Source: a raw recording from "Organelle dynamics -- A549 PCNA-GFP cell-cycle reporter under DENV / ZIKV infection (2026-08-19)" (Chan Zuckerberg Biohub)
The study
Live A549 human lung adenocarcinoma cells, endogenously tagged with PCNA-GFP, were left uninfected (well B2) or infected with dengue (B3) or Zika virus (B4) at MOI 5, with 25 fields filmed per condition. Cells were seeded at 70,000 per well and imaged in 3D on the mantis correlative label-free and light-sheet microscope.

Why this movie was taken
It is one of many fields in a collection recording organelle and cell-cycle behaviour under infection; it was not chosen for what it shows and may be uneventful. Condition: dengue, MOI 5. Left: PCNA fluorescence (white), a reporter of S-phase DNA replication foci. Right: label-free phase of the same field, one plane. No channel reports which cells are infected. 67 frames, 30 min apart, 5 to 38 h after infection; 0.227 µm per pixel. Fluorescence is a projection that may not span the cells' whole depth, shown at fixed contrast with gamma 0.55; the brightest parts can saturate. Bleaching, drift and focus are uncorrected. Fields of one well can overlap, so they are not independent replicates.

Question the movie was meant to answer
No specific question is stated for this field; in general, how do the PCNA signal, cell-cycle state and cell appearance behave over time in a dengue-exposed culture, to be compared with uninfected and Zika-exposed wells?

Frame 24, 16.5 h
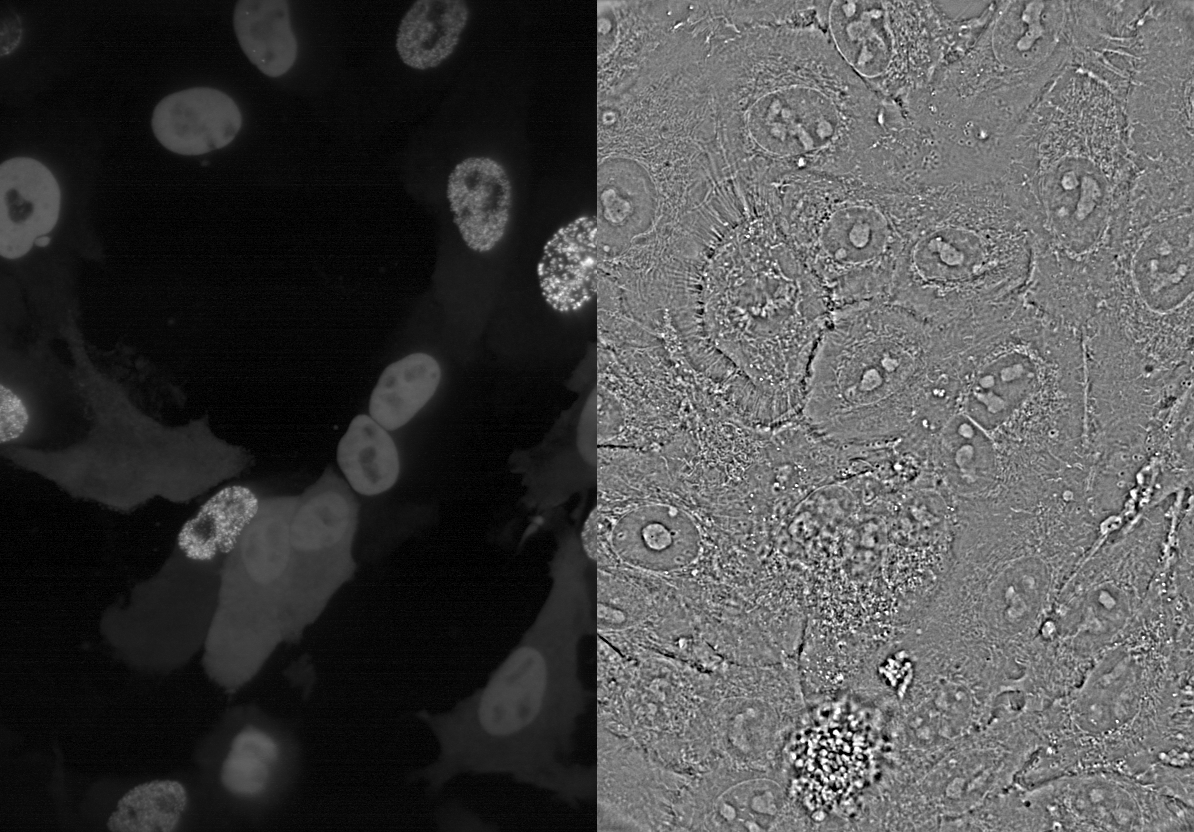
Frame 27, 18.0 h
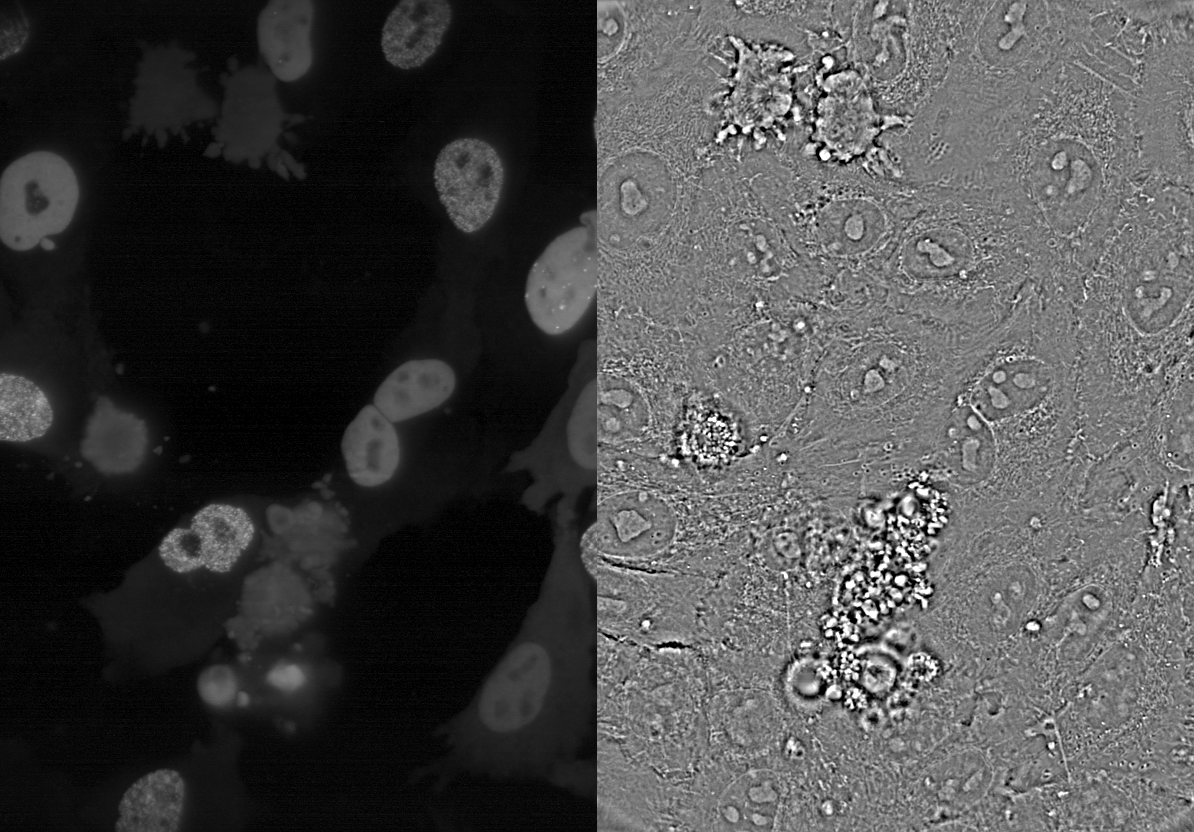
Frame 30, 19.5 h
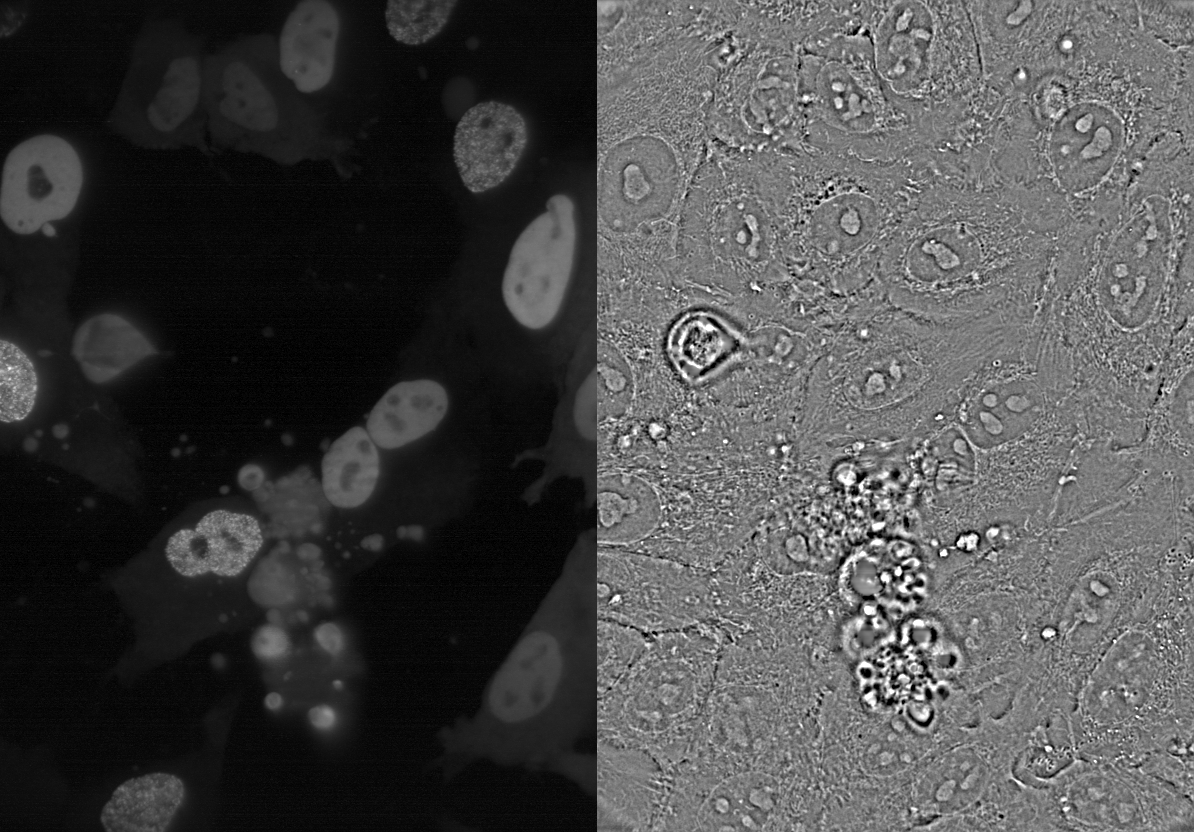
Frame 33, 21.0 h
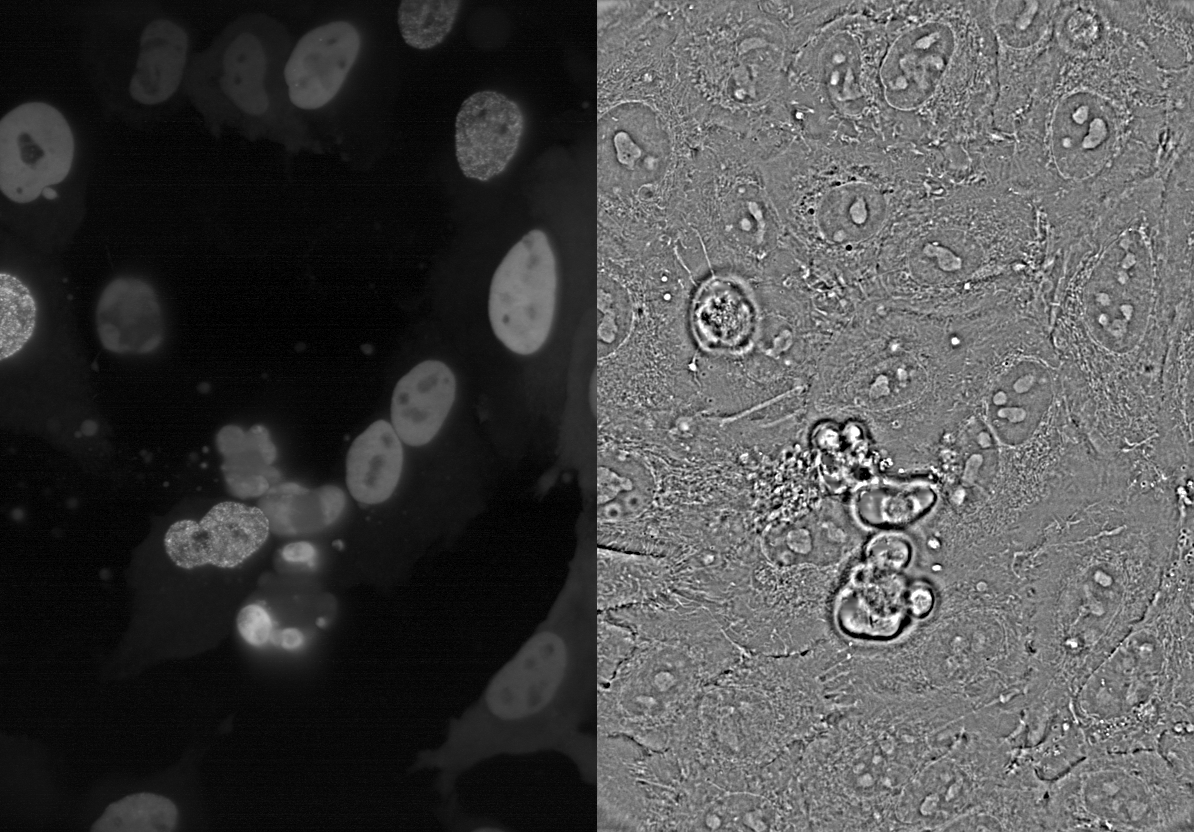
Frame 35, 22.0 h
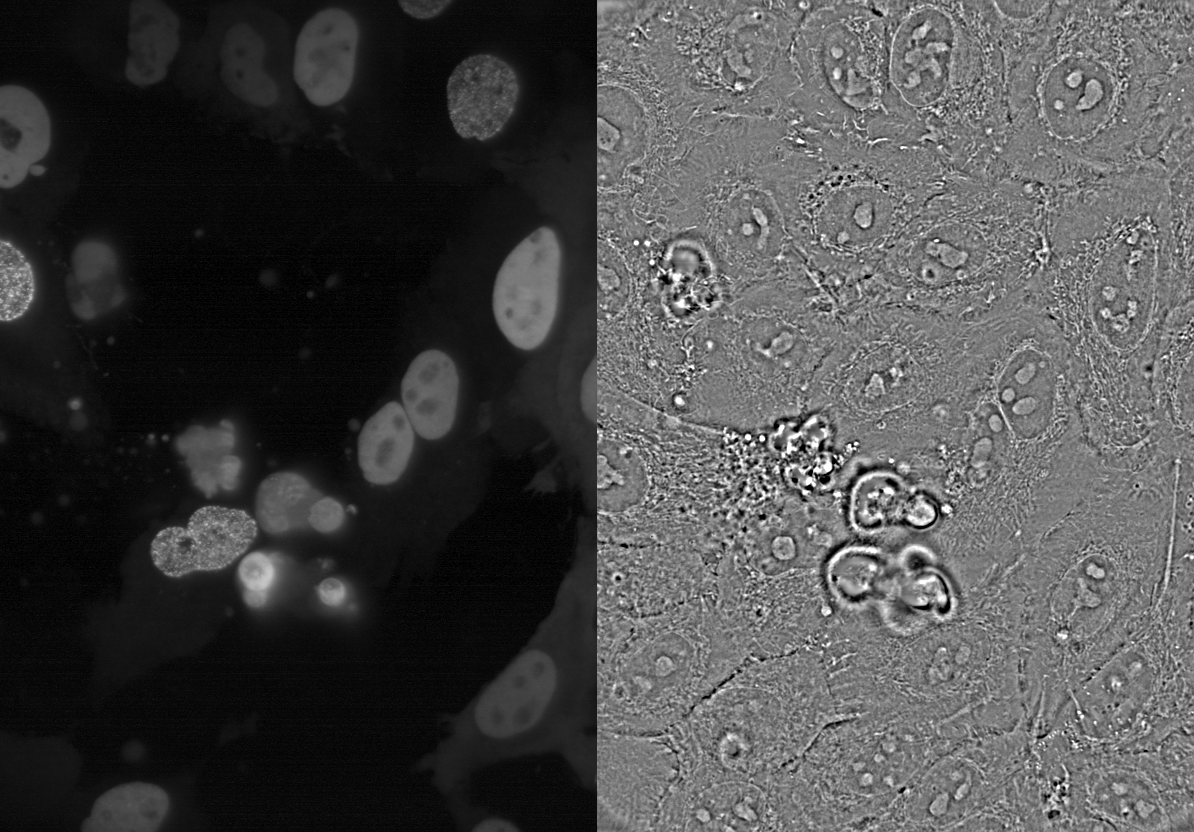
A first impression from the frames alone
Cells with detectable PCNA-GFP die or arrest while untagged or silent neighbours keep dividing. Seen in frames: about eleven probable deaths among PCNA-positive cells and no PCNA-positive mitosis after 18 h, against one clear death and at least seven divisions among PCNA-negative cells, interleaved in the same field. Established knowledge: dividing cells need PCNA, so the dark cells lack the tag or its expression, not the protein. Inference: the culture may contain two sublines that differ in infection permissiveness, interferon response or tolerance of tag and light. It also means that a PCNA-only readout would report a collapse of cycling that the phase channel contradicts. Phase-only deaths may be under-counted.

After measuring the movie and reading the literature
Unlabelled cells outlive labelled neighbours in dengue culture
In one filmed field of lung cells exposed to dengue virus, about ten to twelve cells carrying the glowing PCNA label died while only one dark cell clearly died and dark cells divided at least seven times, so a readout using only the glowing cells would misjudge the whole field.

Three tests this claim needs could not be run: viral antigen per cell, genotype of bright and dark cells, and fate without fluorescence light. What follows shows a difference in fate, not its cause.

The field holds two kinds of A549 cell side by side: cells with a clear PCNA-GFP nucleus and cells whose nuclei show in phase but not in fluorescence. Both exist in the uninfected well, so infection does not create the dark class.

In the main dengue movie their fates part. From 16 h onward about ten to twelve GFP-positive cells bleb, round up and remain as debris, including two sisters. One dark cell clearly dies. Dark cells divide at least seven times after 18 h; the last GFP-positive division seen is at 17.5-18 h. An automated count in dark places gave six independent transient events and one death.

I then measured the share of area covered by the coarse phase texture of dying cells. In GFP-positive area it reaches 19% in the main field and 13-16% in two other dengue fields and the Zika field, against at most 1.4% in two uninfected fields. Dark area stays lower in all four infected fields, but not everywhere by much: in the densest dengue field the contrast is about twofold, and dark texture also rises in another dengue field and under Zika. Three lasting dark events in each of two dengue fields suggest some dark cells die too. The ratio between classes is also high in uninfected fields, because GFP-positive cells are coarser in phase; only the absolute rise is informative.

Could the data handling produce this? The fluorescence projection and its black point may hide dim GFP, so 'dark' means undetected. Rounded cells that rise out of the projection would look darker, which works against the finding. A single phase plane may miss lifted dark corpses, which works for it. Neither explains GFP-positive nuclei followed by eye into death. Times and fields are excerpts; each condition is one well and fields may overlap.

In the uninfected field viewed, GFP-positive cells divided about five times without dying, so tag or light alone is unlikely to be the cause. Arrest of GFP-positive cells is not established: few remain, and my detector failed its control.

The likeliest reading is a mosaic of sublines. Huh7 lines differing in hepatitis C cytopathic effect are the nearest result opened, with RIG-I-deficient A549 dying of Zika. What remains new is a mosaic within one dish, marked by the reporter. PCNA-only analysis of this field samples mainly the cells that die.

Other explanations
1. Tag, editing or light sensitises cells only when infected: tag or light alone is unlikely, since uninfected GFP+ cells survived and divided; the interaction is untested. About 15%.
2. Clonal patchiness: GFP+ cells are clustered sisters, so deaths are not independent (two dead cells are sisters). Against: same direction in four fields; dark area within 23 µm of dying GFP+ material is little affected (0.6-2.7% against 21-34%), though that test is conditioned on green death and so favours the green side. About 15%.
3. Detection bias: GFP+ cells are coarser in phase, dying cells may shed GFP on dark areas, lifted dark corpses may be missed in one phase plane, and GFP- area includes empty or flat ground. It inflates area ratios, as the high ratios in uninfected fields show. It does not explain the deaths followed by eye from GFP+ nuclei, nor the absolute rise only in infected wells. About 10% as the full explanation.
4. Dark cells die later than 38 h: not excluded; GFP- texture does rise late in two fields. About 10%, overlapping with the best explanation.
5. Dark cells are quiescent low-PCNA cells of the same line: rejected in the two fields viewed, where they divide.

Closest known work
Nearest opened: PMC2720605 (opened in part). Huh7 lines from different sources differ in hepatitis C cytopathic effect, not simply with replication. Same: sublines of one line differ in death from a member of the flavivirus family. Left as new: the two classes share one dish, are marked by reporter status, and are followed live under dengue.
PMC7349056 (opened in part): A549 RIG-I knockout clones undergo Zika-induced apoptosis, wild type and MDA5 knockout do not. Same cells and virus, genotype-dependent death; differs: engineered knockouts, separate cultures, low MOI over days. Its wild-type A549 resist, which resembles the dark class but is not a test of it.
PMC3772841 (opened in part): MDCK clones differ in supporting influenza; differs: virus, and replication rather than death.
PMC7401084 (not opened, abstract): CRISPR-targeted reporters are variably expressed or silenced; no infection.
PMC5464964 (not opened, abstract): endogenous PCNA as a cell-cycle reporter; no infection.

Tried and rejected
A size-and-persistence detector on all phase-texture blobs: too many texture false positives to count GFP+ mitoses. A nuclear-dispersal division detector failed its positive control (missed the known divisions in the uninfected field); its late hits in dengue and Zika fields would argue against arrest but are not reliable either way. The ratio of GFP+ to GFP- dying area as a test for infection: rejected, because it is also high in uninfected fields. A fluorescence histogram gives no two separate pixel populations, so class depends on nucleus, component or threshold. Viewing further movies after a check was blocked by the picture limit.

